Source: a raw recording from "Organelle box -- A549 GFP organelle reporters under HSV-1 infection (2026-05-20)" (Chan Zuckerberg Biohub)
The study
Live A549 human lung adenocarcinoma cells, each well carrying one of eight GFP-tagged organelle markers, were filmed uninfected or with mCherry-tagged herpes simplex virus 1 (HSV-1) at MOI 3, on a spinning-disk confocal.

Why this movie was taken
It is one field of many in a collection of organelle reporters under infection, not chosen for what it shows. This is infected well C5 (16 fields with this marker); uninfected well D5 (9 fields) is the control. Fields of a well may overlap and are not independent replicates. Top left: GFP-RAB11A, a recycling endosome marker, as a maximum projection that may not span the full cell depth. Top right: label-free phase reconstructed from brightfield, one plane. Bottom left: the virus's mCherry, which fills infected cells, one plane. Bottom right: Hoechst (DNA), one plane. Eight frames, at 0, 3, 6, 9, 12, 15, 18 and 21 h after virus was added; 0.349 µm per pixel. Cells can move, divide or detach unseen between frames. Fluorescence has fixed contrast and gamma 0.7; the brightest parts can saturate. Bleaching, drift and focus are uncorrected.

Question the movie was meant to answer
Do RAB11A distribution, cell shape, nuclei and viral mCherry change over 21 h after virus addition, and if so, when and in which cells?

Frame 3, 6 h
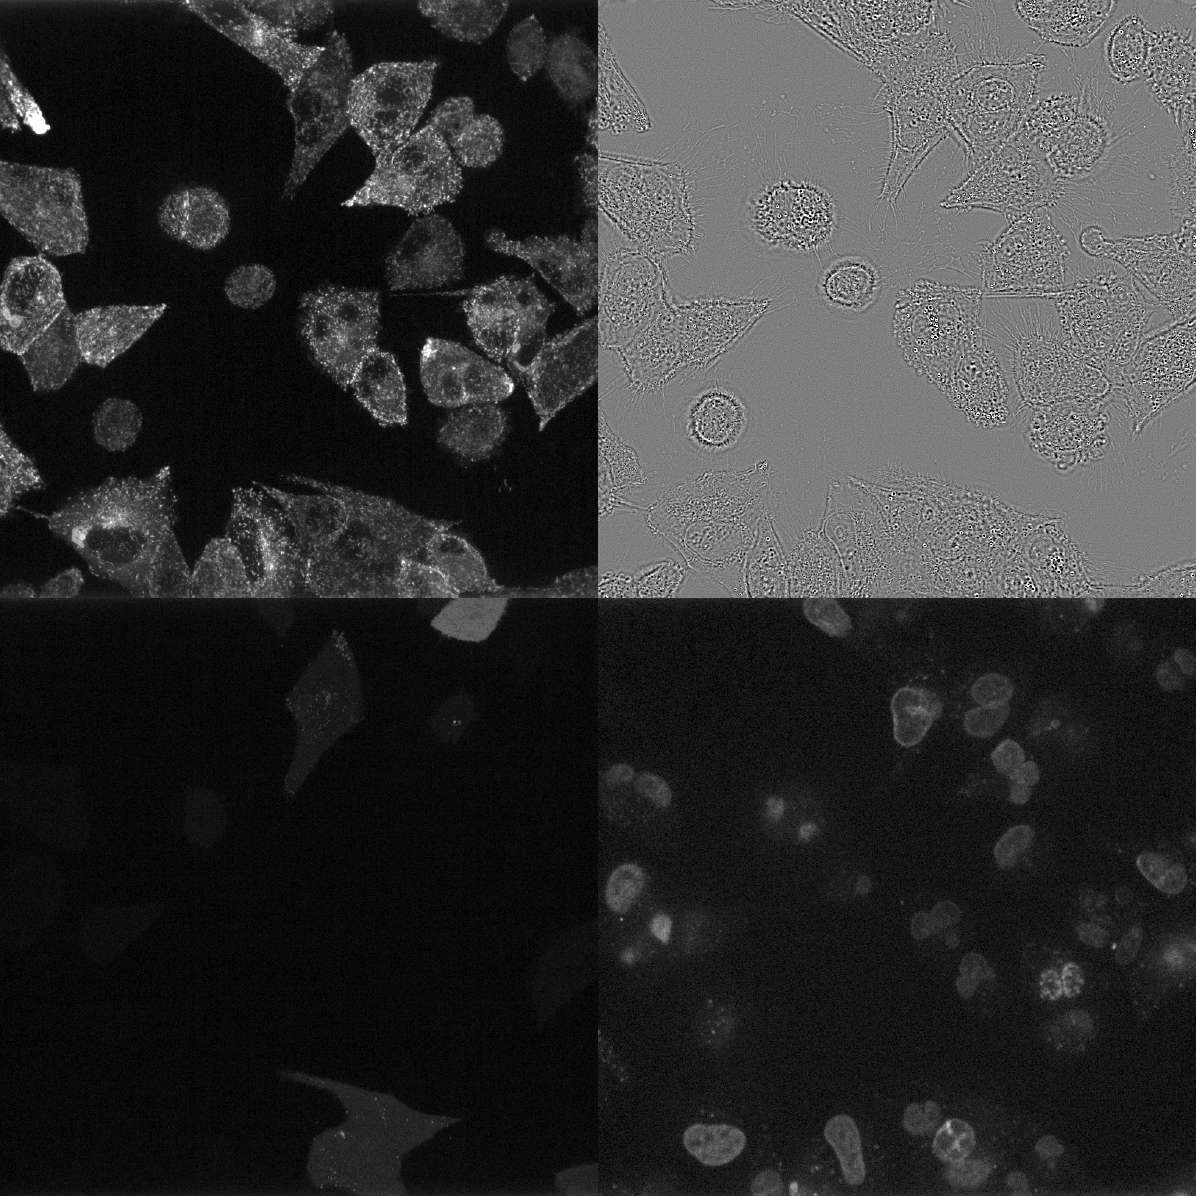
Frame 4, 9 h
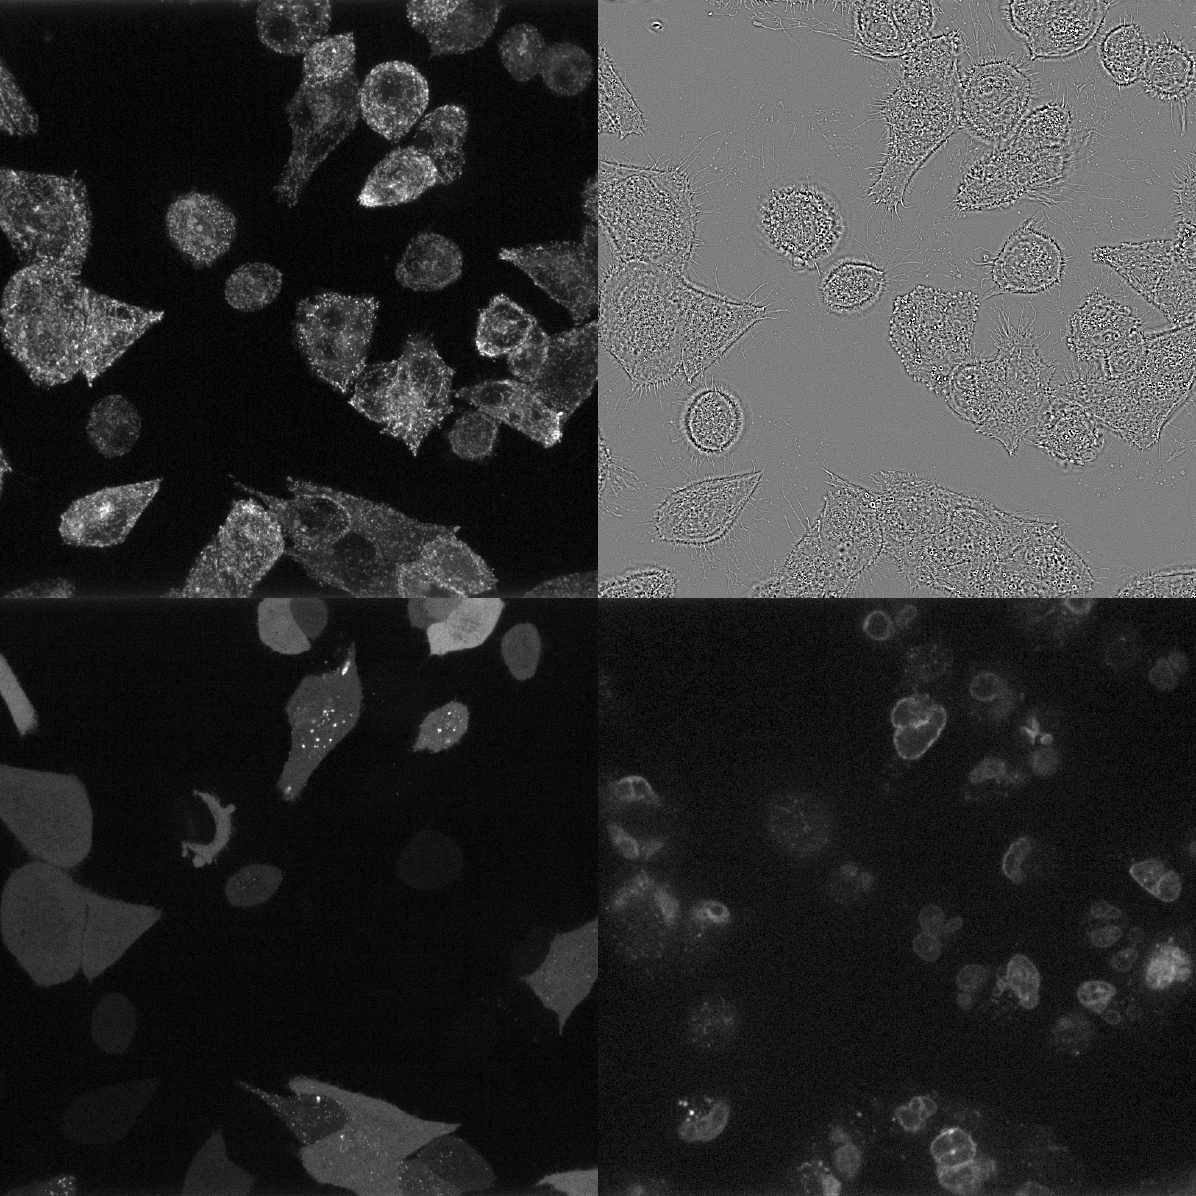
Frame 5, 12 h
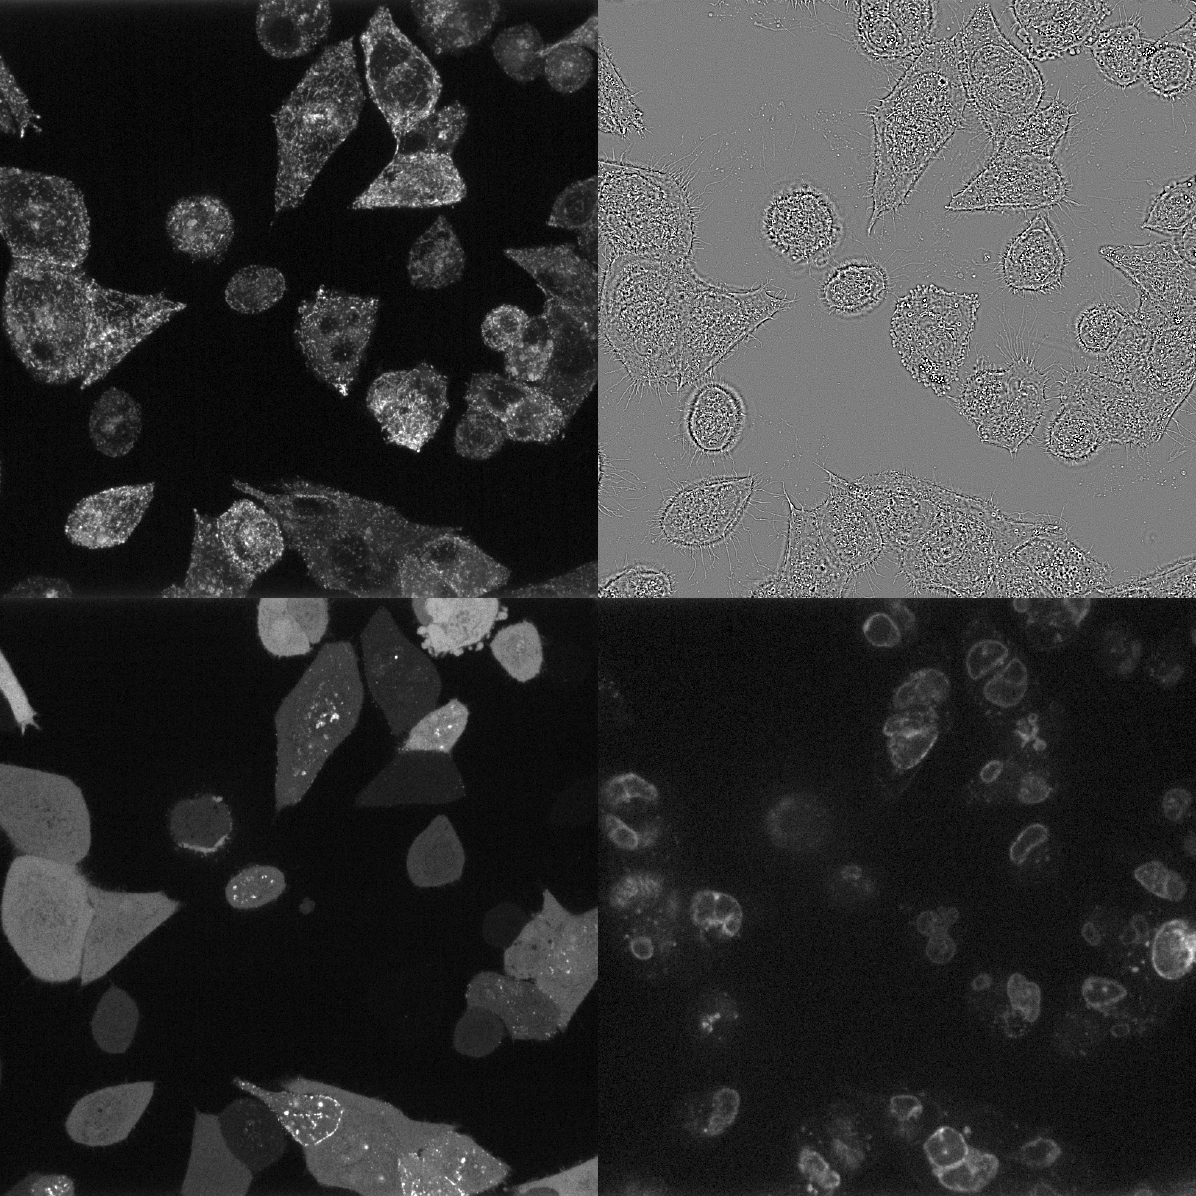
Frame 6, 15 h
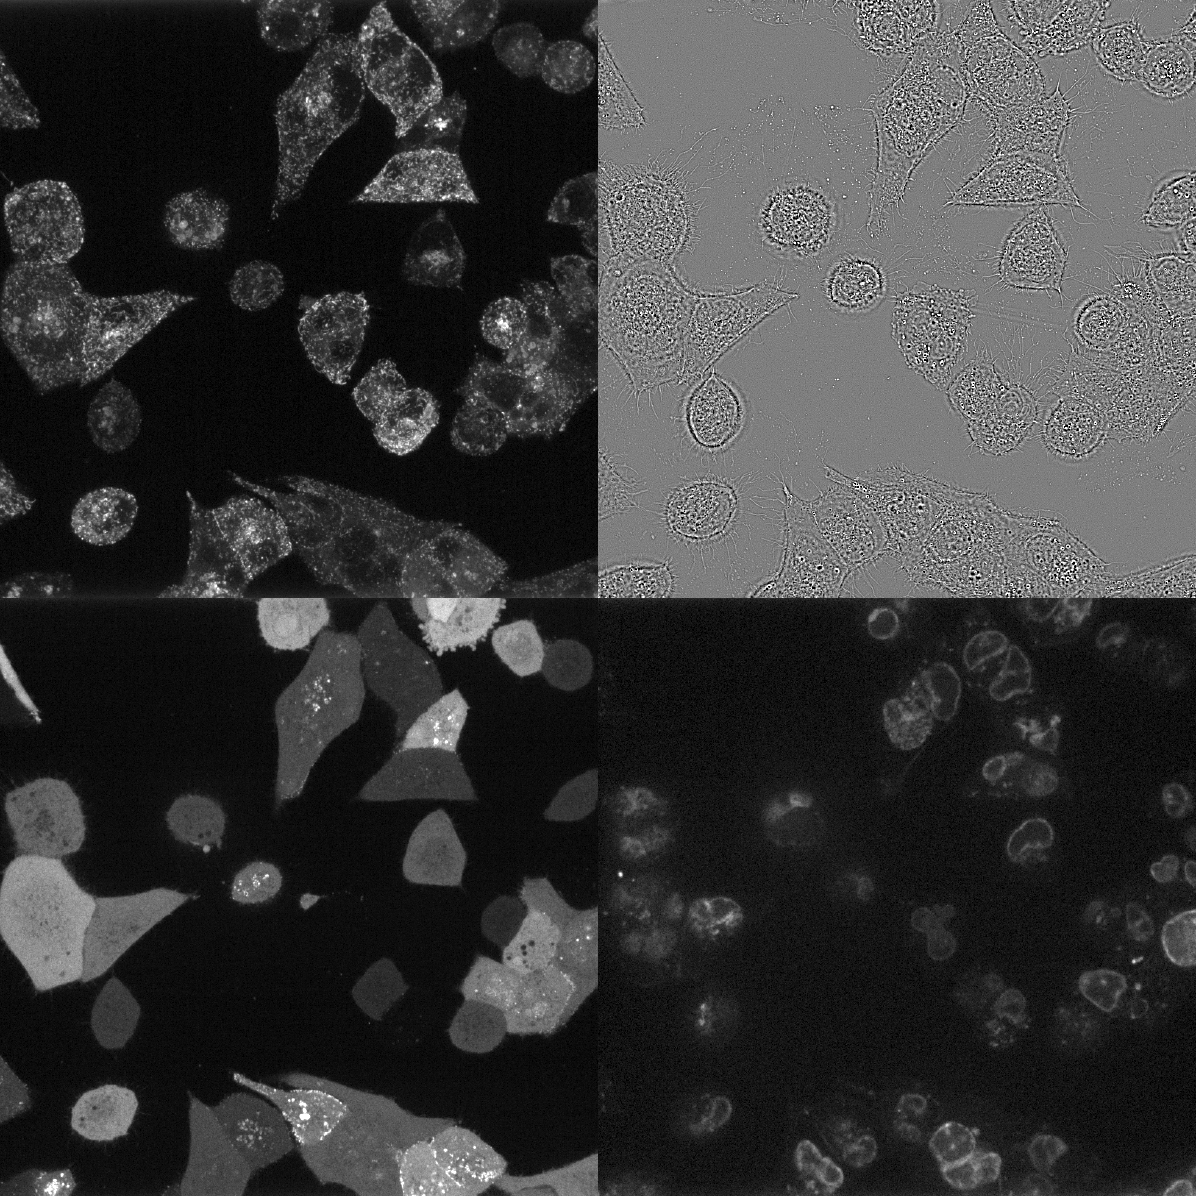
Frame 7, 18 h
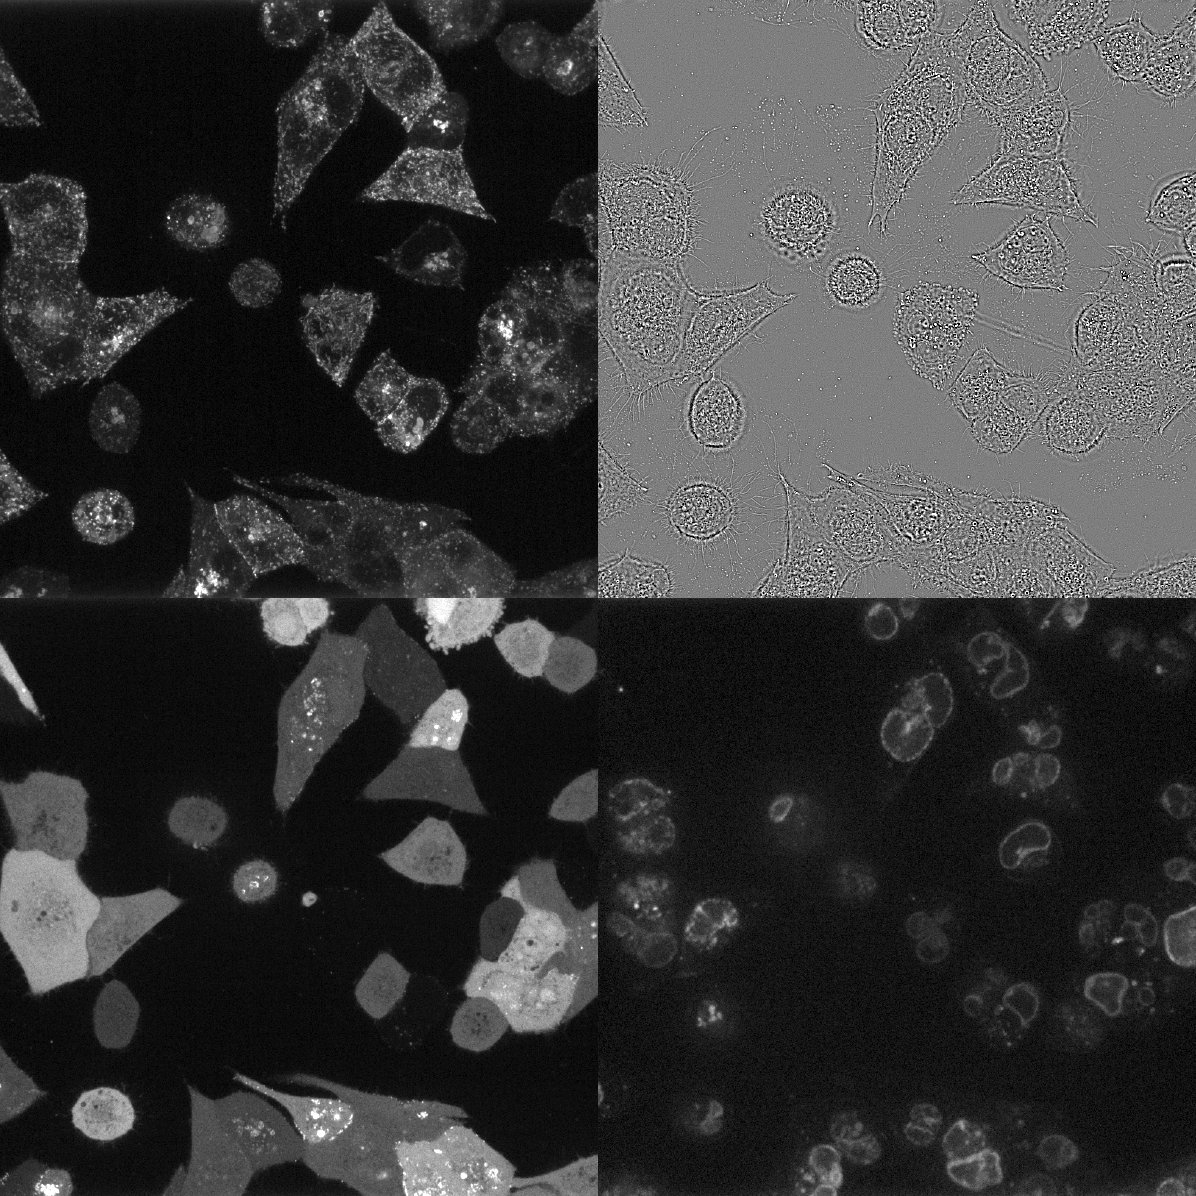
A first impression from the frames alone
A bright mCherry crescent around a dark partner thins to a rim and vanishes as the partner fills with mCherry. Seen: at 9 h a ragged, blebbed mCherry crescent wraps one side of a near-silent body. At 12 h the body is faintly filled and the crescent is only a rim. At 15 h one fairly even disc remains with a small bud. Inference: the loss of the bright part and the filling of the dark part look coupled. The reporting cell may have been engulfed, partly internalised or fused into its neighbour, handing over cytoplasm and virus. Alternatives are independent expression in the partner while the crescent cell dies and detaches, or rotation of a rounded pair through the single mCherry plane. The notes record the change but not possible transfer.

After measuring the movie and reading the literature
Glowing infected cell wraps neighbour, then disappears from view
Among herpes-infected lung cells, one glowing cell curled as a blebbing crescent around a touching, nearly dark neighbour and then vanished from the imaged plane, while the neighbour lit up at a rate seen in cells that had no bright cell nearby, although a later fusion of the two cannot be ruled out.

The first reader's picture is real, in one object. At 9 h a blebbing mCherry crescent, about 4 µm thick, curves round a body some twelve times dimmer; at 12 h the body is evenly filled and the crescent is a 1.6 µm rim; at 15 h an even disc remains with a bud and a bright edge patch. It is not saturation or drift. But mCherry and Hoechst are single planes, there is no membrane marker and there are 3 h gaps, so enclosure, fusion and the crescent's fate cannot be tested. A single slice could itself make a crescent seem to vanish.

The frame before helps. At 6 h this is already a doublet: two Hoechst objects, a straight RAB11A line between the halves and faint mCherry on one side. Two cells rounded together and one began expression first.

A handover is not needed for the filling. Among 63 other late-onset patches in four infected fields, 13 were dimmer than the disc at 12 h and 15 at 15 h; 19 had no bright signal within 14 µm at 9 h and still reached 0.060 to 0.197 at 12 h, against 0.071. In 3 of 3 measured pairs the dim partner filled while the bright cell persisted. At 12 h the body was half filled behind a sharp threefold step, so the cytoplasms were probably not open to each other then. HSV-1 onset is known to vary by more than 3 h between cells (PMC5671993).

Some results go the other way. Crescent loss and the second half of the filling share one interval. The disc plateaus after 15 h, as 26 of the 63 patches do. And of six other bright-dim pairs inspected, five kept two compartments but one did not: in C_5_15 a bright, GFP-poor crescent beside a dim GFP-rich cell became one even body at 12 h, with GFP spread across it and several nuclear outlines inside. That looks like fusion, which HSV-1 is known to cause (PMC3223518), and raises fusion for the main pair to about 25%. The unmixed bright patch at 15-18 h argues against it. Shedding or thinning (about 40%) fits the blebs and shrinkage, yet GFP loss is barely beyond three neighbours and no large fragment is seen. Turning out of plane is about 30%.

Entosis papers show similar wrapping in uninfected tumour cells, where the inner cell usually dies; here it is the outer one that is lost from view. The record has no paper. What is left as new is the geometry of one doublet: most likely staggered infection of two touching cells, with fusion as the serious rival.

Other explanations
1. Fusion between 12 and 15 h (about 25%). For: in C_5_15 a bright, nearly GFP-free crescent beside a dim GFP-rich cell at 9 h (mCherry 0.055 against 0.024 in profile) becomes one flat mCherry body at 12 h (0.08-0.10). GFP in the former crescent rises from 0.04-0.07 to 0.10-0.12, and several nuclear outlines share one body to 21 h. So this virus-cell pairing can plausibly fuse; in that pair, a GFP cell spreading over the other is not strictly excluded. Against in the main object: a step at 12 h with the body already filling; simple mixing of the 12 h signals predicts about 0.086, observed 0.138, so synthesis is needed anyway; a bright patch remains unmixed at 15-18 h.

2. Outer cell dies, sheds or thins (about 40% for crescent loss). For: blebs, bud, diameter 24 to 18.5 µm, GFP down 50% over 9-21 h against 17, 37 and 45% in three neighbours, a weak contrast. Against: no sizeable mCherry fragment within about 75 px at 12-18 h; no death marker.

3. Doublet turns or stacks out of the single plane (about 30% for crescent loss). For: nuclei go in and out of plane. Does not explain the filling.

4. Engulfment with handover of cytoplasm or virus (about 5-10%). Closed encirclement never seen; not excluded.

5. Dark body is a nucleus or vacuole (under 5%): GFP puncta lie over it and it was a separate half at 6 h.

6. Optical glare explains the 12 h fill: rejected, the fill is flat from centre to rim.

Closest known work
PMC5671993 (opened by passage), the nearest. Same: mCherry HSV-1 time-lapse, MOI 5; onset differs by more than 3 h between cells, enough for the lag here. Differs: Vero, mCherry-NLS, no wrapping in the passages read. Left as new: only the geometry of one doublet.

PMC3223518 (opened by passage). Review that mentions HSV-1-induced cell-cell fusion, so fusion is a known possibility. Differs: no movie of a wrapped pair in the passages read.

PMC5624876 (opened by passage). Same: one adherent tumour cell covers another; inner cell degraded in 9 of 13, escaped in 4. Differs: uninfected A431 and MCF7; enclosure proved by electron microscopy; here the wrapping cell is the one lost from view.

PMC5505699 (opened by passage). Rounding and de-adhesion promote entosis. Differs: Cdc42 depletion and mitosis, no HSV.

PMC10907354 (opened): entosis review, no match for virus, viral or infect.

PMC6249643 (search opening only): label-free HSV cytopathic effects; pair wrapping not mentioned there.

No direct match for HSV with cell-in-cell.

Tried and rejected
- My first draft said the sequence recurred in 0 of 3 fields and gave fusion about 10%. Closer viewing of C_5_15 found a probable fusion pair, so I raised fusion to 25% and changed the verdict on the interpretation to cannot tell.
- mCherry conservation: rises, but one plane cannot decide transfer.
- Generic concavity screen: dozens of hits from uneven brightness; rejected. Stricter screen recovers the known case at 9 and 12 h and a C_5_11 pair (341,511) at 18-21 h; its C_5_11 hit at (401,202), 12 h, proved to be a concave bright cell beside a dim one, both persisting. It missed the C_5_15 pair (400,60), so its negatives do not count.
- Nuclei per object in one Hoechst slice: two at 6 h, then one to two; unreliable because nuclei leave the plane.
- Uninfected GFP fields look spread; they do not show that wrapping is infection-specific.

